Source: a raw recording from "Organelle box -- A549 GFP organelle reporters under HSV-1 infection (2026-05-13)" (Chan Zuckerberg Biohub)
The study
Live A549 human lung adenocarcinoma cells, each well carrying one GFP-tagged organelle marker, are left uninfected or infected with mCherry-tagged herpes simplex virus 1 at MOI 3, and imaged by spinning-disk confocal every 3 h.

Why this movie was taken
It is one of 8 uninfected control fields (well A5) with this marker, to set beside 15 infected fields (well B5). Top left: GFP-tagged RPL36, a marker for ribosomes, as a maximum projection that may not span the cells' whole depth. Top right: label-free phase, one plane. Bottom left: the mCherry channel for the virus, one plane; no virus was added here. Bottom right: Hoechst (DNA), one plane. There are 8 frames, at 0 to 21 h after virus was added to the infected wells; 0.352 µm per pixel. Cells can move, divide or detach unseen between frames. Fluorescence is reduced in size and shown with gamma 0.7 and fixed contrast, and the brightest parts can saturate. Bleaching, drift and focus are uncorrected. Fields of one well may overlap and are not independent replicates. The field was not chosen for what it shows.

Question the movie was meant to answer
Without virus, how do the cells, their nuclei and the RPL36 signal look over 21 h, and does anything change?

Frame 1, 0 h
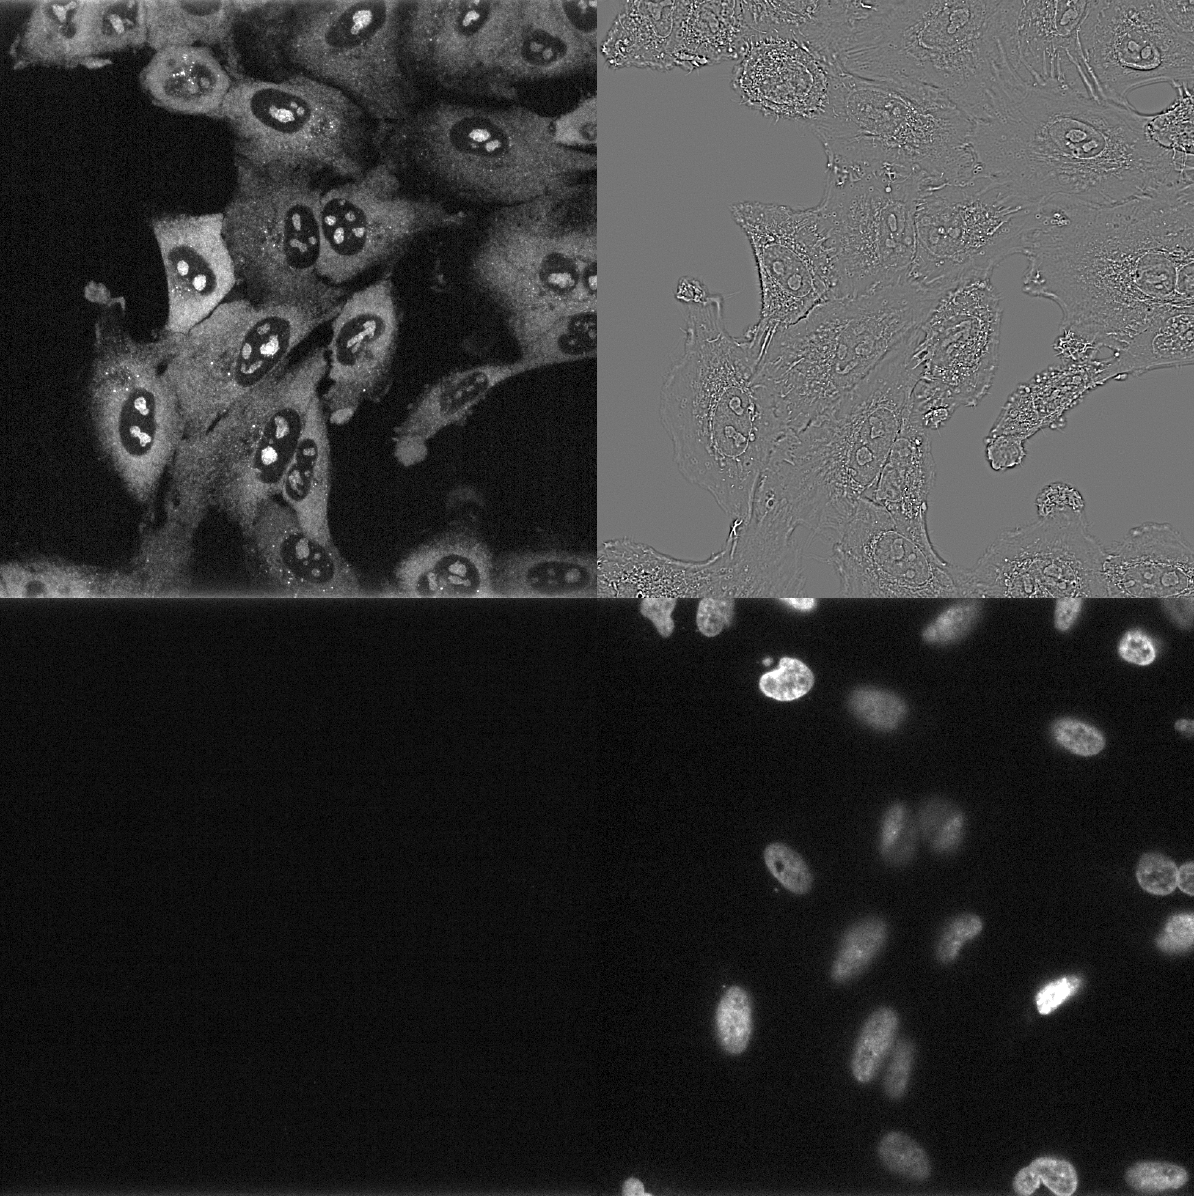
These A549 cells are running a ribosome production line, and GFP-tagged RPL36 marks both ends of it. RPL36 is a large-subunit protein: it is made in the cytoplasm, imported into the nucleus, assembled with rRNA in nucleoli, then exported in pre-60S particles that mature and translate in the cytoplasm. The tag shows this distribution, with bright nucleoli, usually two to five per nucleus, set in dark nucleoplasm and surrounded by diffuse cytoplasmic signal. It reports where the protein is, not how fast ribosomes are made.

HSV-1 replicates in the nucleus and is known from other work to push chromatin aside, alter nucleoli and take over translation. This uninfected well shows what culture and imaging alone do.

At 0 h most cells are spread, attached and in interphase, with smooth oval nuclei, and they form a loose sheet with open space to move into. No clear mitotic figure is visible, and the mCherry channel is empty. The population is already uneven: RPL36 level varies between cells, and a narrow cell at the edge of the gap has a small, very Hoechst-bright nucleus with weak nucleoli. A rounder cell has a notched, bright nucleus beside a small DNA body, probably a micronucleus. These two may be stressed, but one frame cannot establish that. The faintest nuclei may simply lie off the Hoechst plane.

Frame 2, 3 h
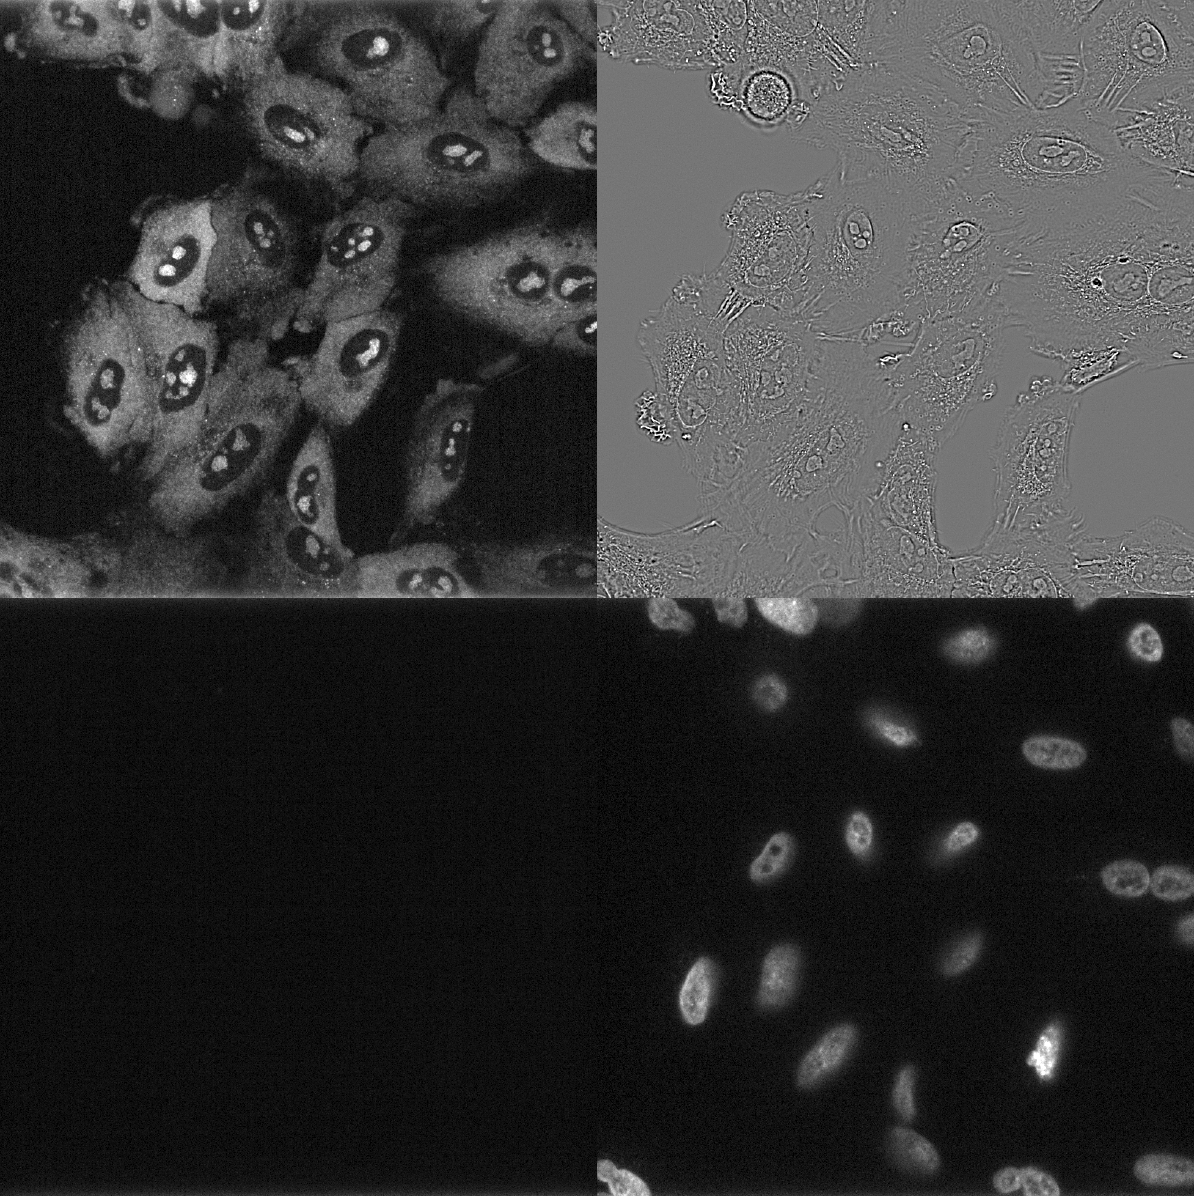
The tagged cells keep RPL36 in the same compartments while the sheet rearranges. Nucleoli remain bright in dark nucleoplasm and cytoplasmic signal persists, so nothing suggests a general collapse of nucleolar organisation. Meanwhile the cells crawl, probably by actin-driven protrusion and adhesion turnover: neighbours whose nuclei lay side by side are now well separated, and the bright RPL36 cell has changed shape and turned its nucleus.

The narrow cell beside the gap, suspected of stress at 0 h, has spread and now shows distinct nucleoli. That weakens the idea that it was dying, although its nucleus is still Hoechst-bright and has become lumpy.

The rounder cell with the notched nucleus has probably become a smooth, refractile sphere about 16 µm across, beside blebby material, with diffuse RPL36 and no clear nucleoli. That combination fits mitotic rounding, in which nucleoli disassemble, but it does not exclude death or detachment. The dim, small Hoechst disc cannot decide it, because a cell that balls up can lift its DNA out of the single Hoechst plane, and no chromosome plate is visible. The mCherry channel remains empty, so this change needs no virus.

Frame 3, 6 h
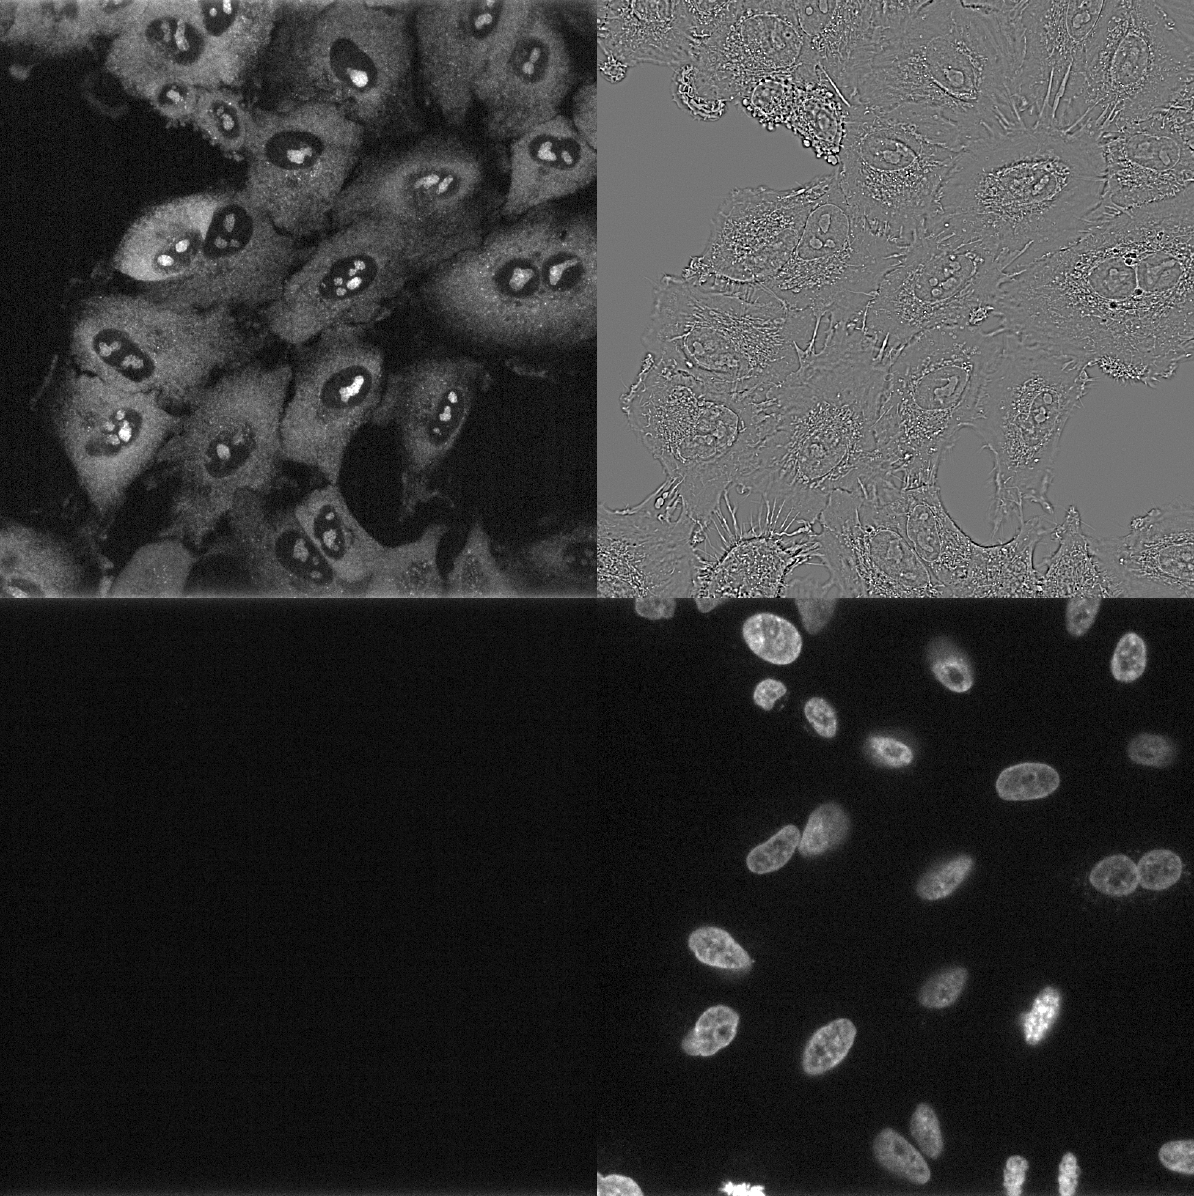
The sheet is proliferating, and the RPL36 marker follows nucleoli through division. The refractile sphere at the upper edge of the gap has been replaced by two small adjoining cells, each with its own nucleus and RPL36-positive nucleoli, so it was most likely rounded for mitosis. One probable daughter has a notched nucleus with tiny DNA bodies beside it, consistent with imperfect chromosome segregation, and both still have blebby edges.

At the bottom edge another cell is in mitosis: it has rounded on retraction fibres, its DNA is an intensely bright, compact mass, and RPL36 is diffuse without nucleoli. In other cells, rDNA transcription stops and nucleoli disassemble at mitosis, most nucleolar proteins spreading into the cytoplasm [PMC7397901]. Nearby, two small, narrow, parallel nuclei with weak nucleoli are probably new daughters rebuilding theirs.

The lumpy, Hoechst-bright nucleus retains distinct nucleoli, arguing against mitosis. Interphase cells keep migrating with RPL36 organisation intact, and mCherry remains empty.

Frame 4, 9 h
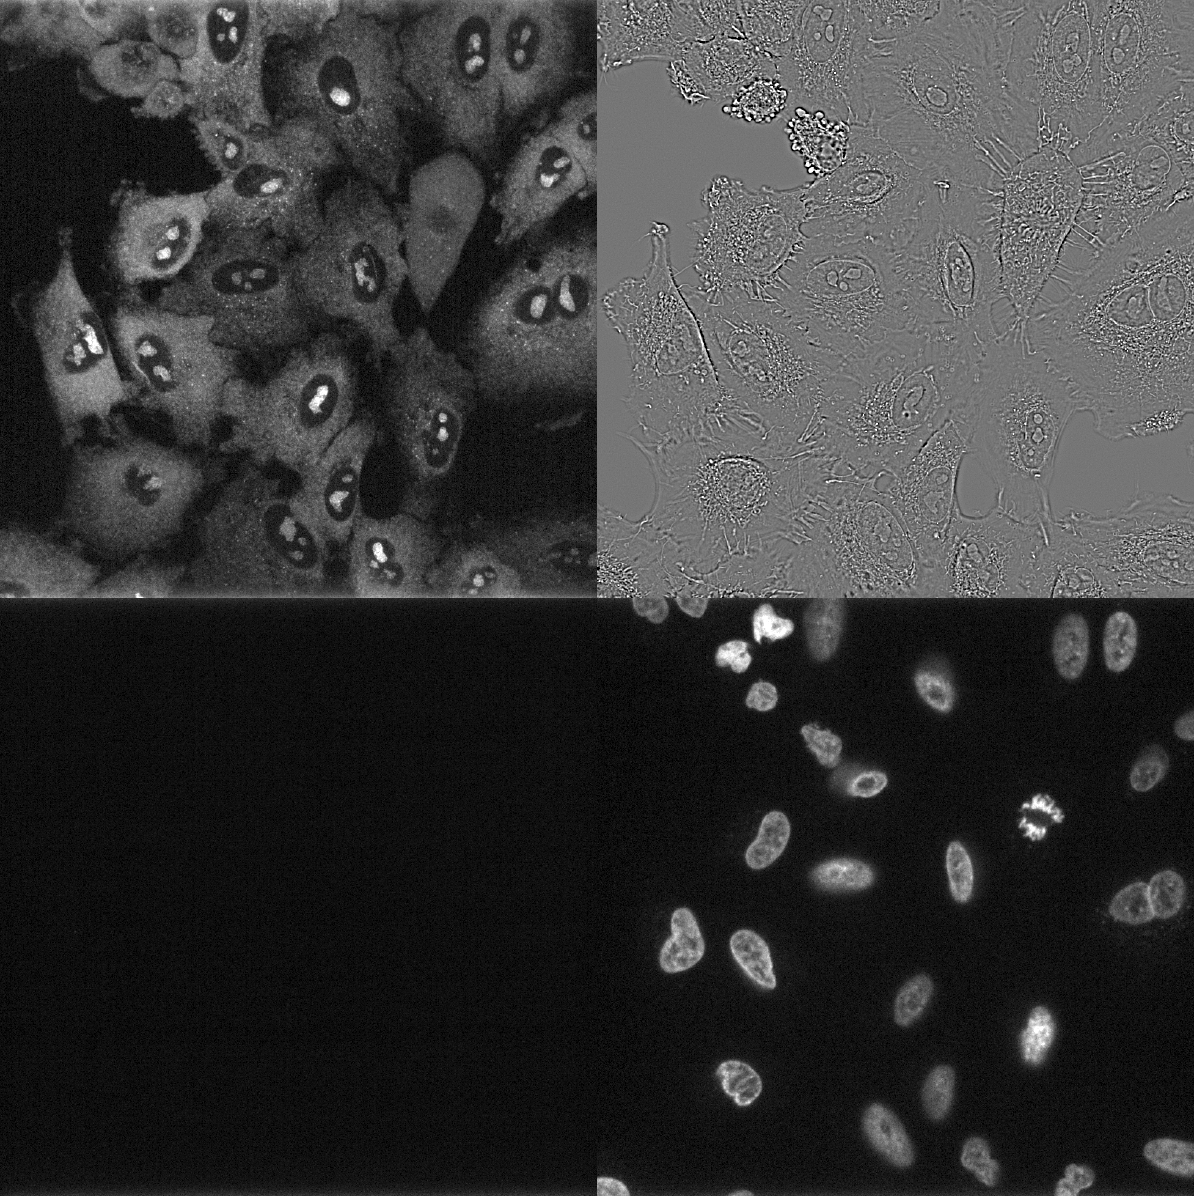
The sheet keeps cycling, and this interval shows both ends of the mitotic nucleolar cycle. The broad central cell that had bright nucleoli at 6 h has narrowed on retraction fibres, and its condensed chromosomes form an open rosette, consistent with prometaphase or metaphase seen down the spindle axis. RPL36 has lost its nucleolar foci and spread evenly through this cell, apart from a dim patch over the chromosomes, as expected once the envelope has opened.

Near the upper gap, two lobed, Hoechst-bright nuclei with weak nucleoli have replaced one large nucleus, probably daughters just out of mitosis. The presumed daughters at the bottom edge now have bright nucleoli, supporting reassembly within about 3 h.

The blebby pair has separated but not flattened, and one nucleus is irregular, so a faulty division or stress remains possible. One lower-left nucleus is creased with faint nucleoli: perhaps prophase, perhaps a folded envelope. Other interphase cells keep their RPL36 pattern, and mCherry remains empty.

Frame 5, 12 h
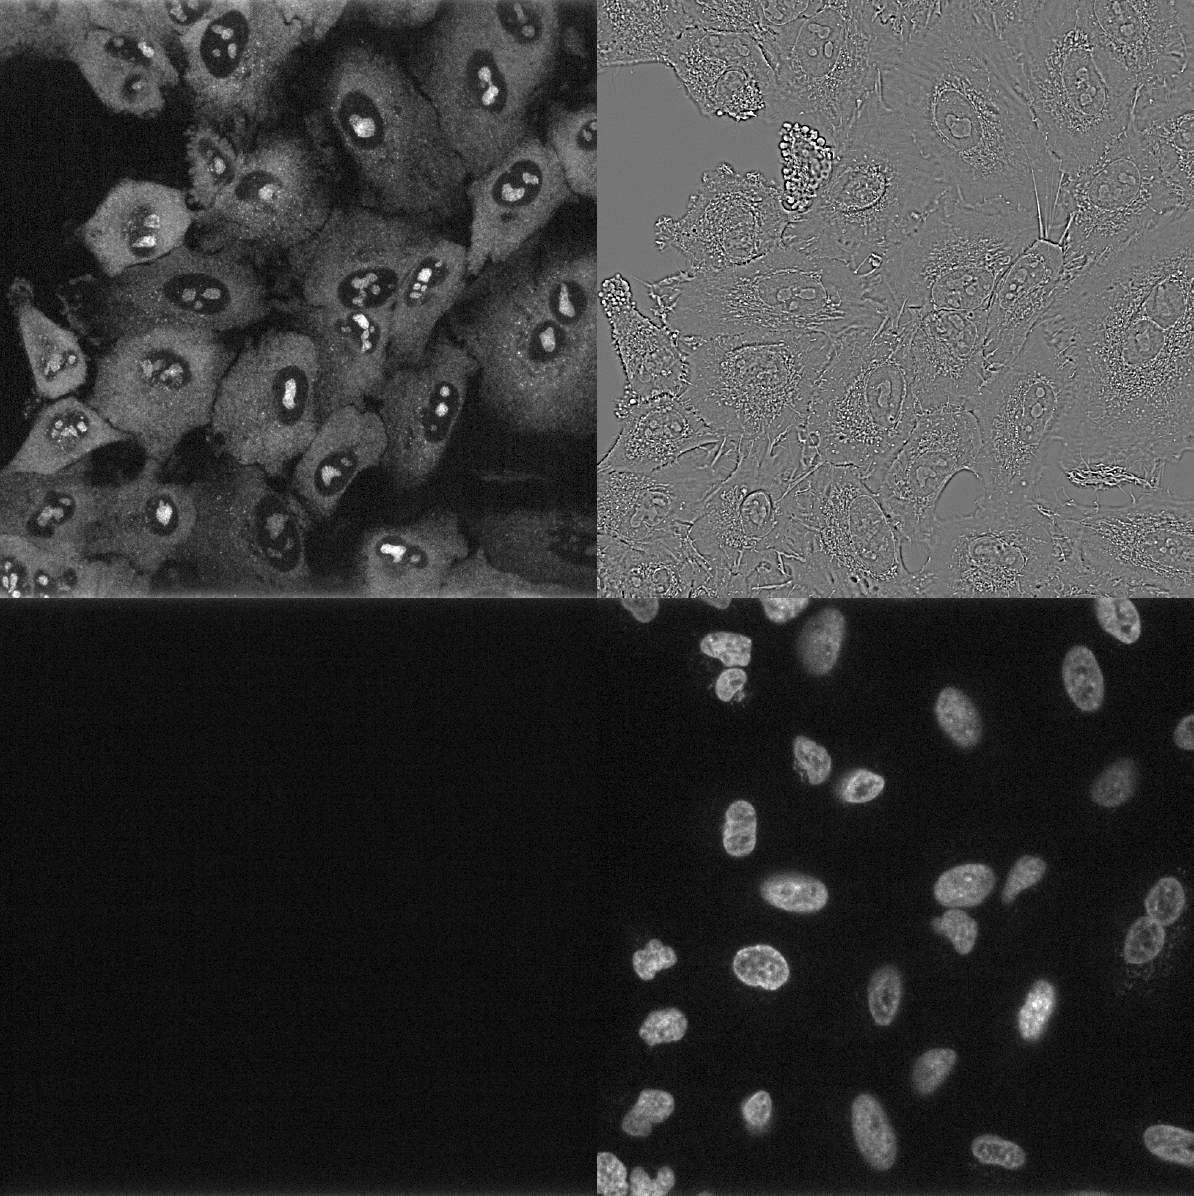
Divisions are finishing across the sheet, and the daughters are rebuilding their nucleoli. The rosette cell has probably given rise to two smaller nuclei beside a larger interphase neighbour; both already hold several bright RPL36 foci. In other cells, returning rDNA transcription nucleates many small nucleoli that later fuse, which may explain these clusters.

The RPL36-rich cell at the left edge had distinct nucleoli at 9 h and is now two small cells with lobed nuclei and several foci, so rounding, segregation and nucleolar reassembly probably all fit within 3 h. The creased lower-left nucleus has probably been replaced by two smaller ones, favouring prophase over a folded envelope. The Hoechst-bright pair near the upper gap has dimmed and regained nucleoli, consistent with chromatin decondensing.

The two blebbing cells now differ. The upper one has largely flattened, with a few blebs left at one edge, while the lower one still blebs over its whole surface. Both keep DNA specks beside the nucleus, consistent with missegregated DNA from their division, though the specks alone cannot show that. The lumpy nucleus persists undivided, and mCherry remains empty.

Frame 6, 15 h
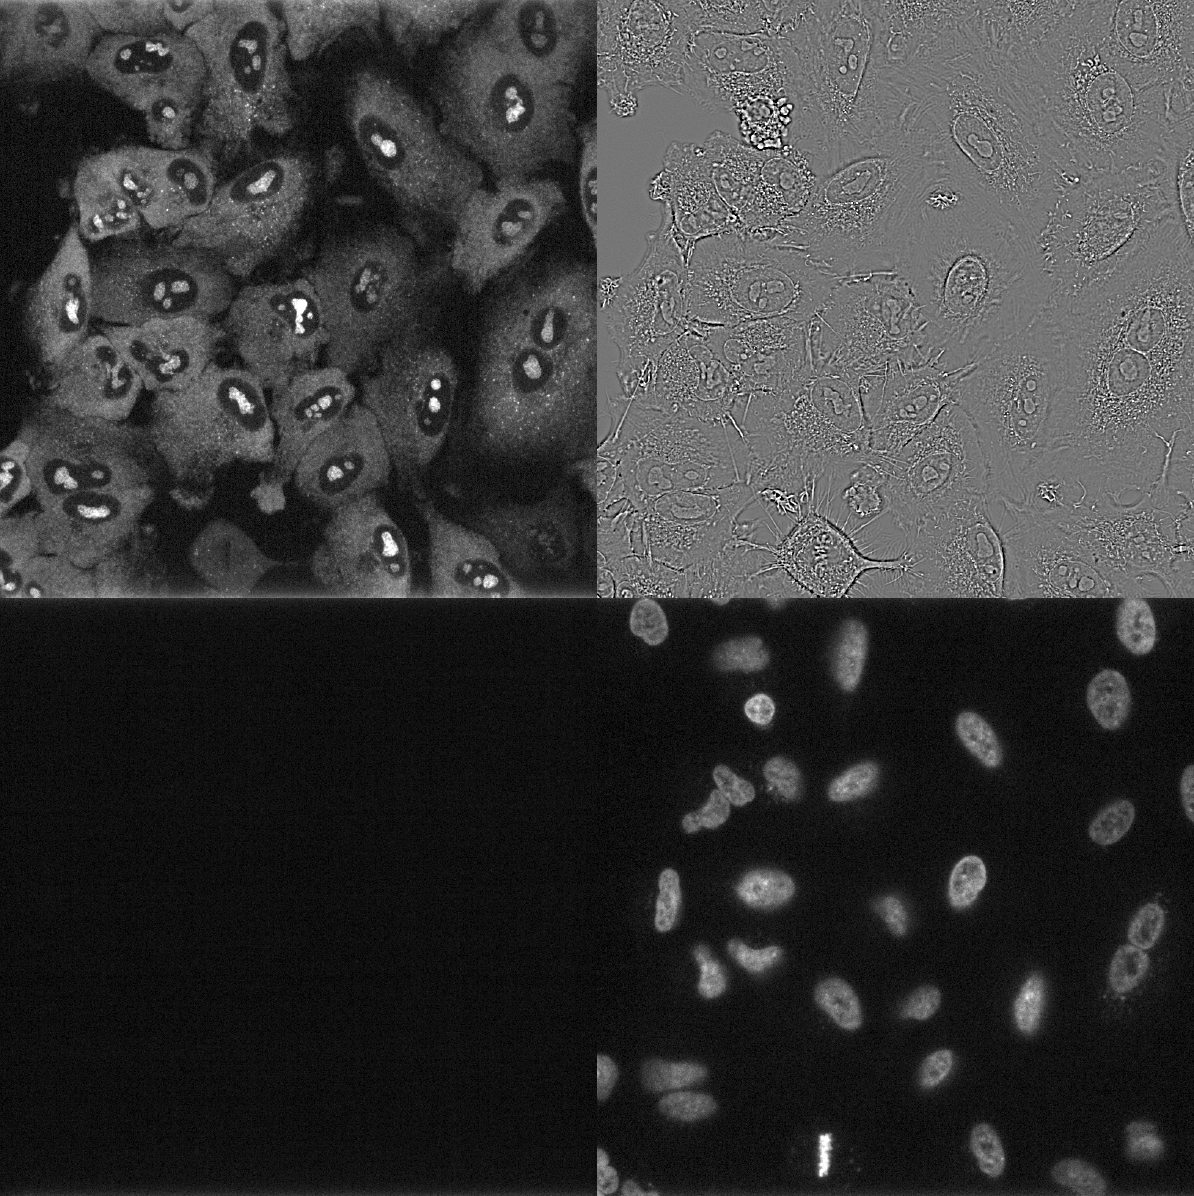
The sheet is still dividing, and one cell near the lower edge has aligned its chromosomes in metaphase. Its DNA is an intensely bright bar, the plate seen edge-on, while the cell hangs on retraction fibres. RPL36 is diffuse and without nucleoli, apart from a faint dark line where the plate excludes it. Further up, a dim RPL36 cell has a compact, Hoechst-bright nucleus with broken-up nucleoli and may be approaching mitosis.

The RPL36-bright cell beside the gap, whose nucleus had coarse, banded chromatin at 12 h, has probably divided: two touching, lobed nuclei with several RPL36 foci each now occupy its place, and a cell border appears to run between them in phase. Below, a large nucleus with coarse chromatin at 12 h has probably yielded two curved ones, their nucleoli already rebuilt. The lumpy, Hoechst-bright nucleus elsewhere in the sheet has not divided and keeps its bright, round nucleoli.

The blebbing sisters have swapped behaviour. The heavily blebbing one has probably spread, keeping DNA specks but regaining a smooth outline, so blebbing was not a commitment to death. Its sister, largely flat at 12 h, has probably drawn in again and blebs around a small, compact, round nucleus that holds one nucleolus; its fate is open. mCherry remains empty.

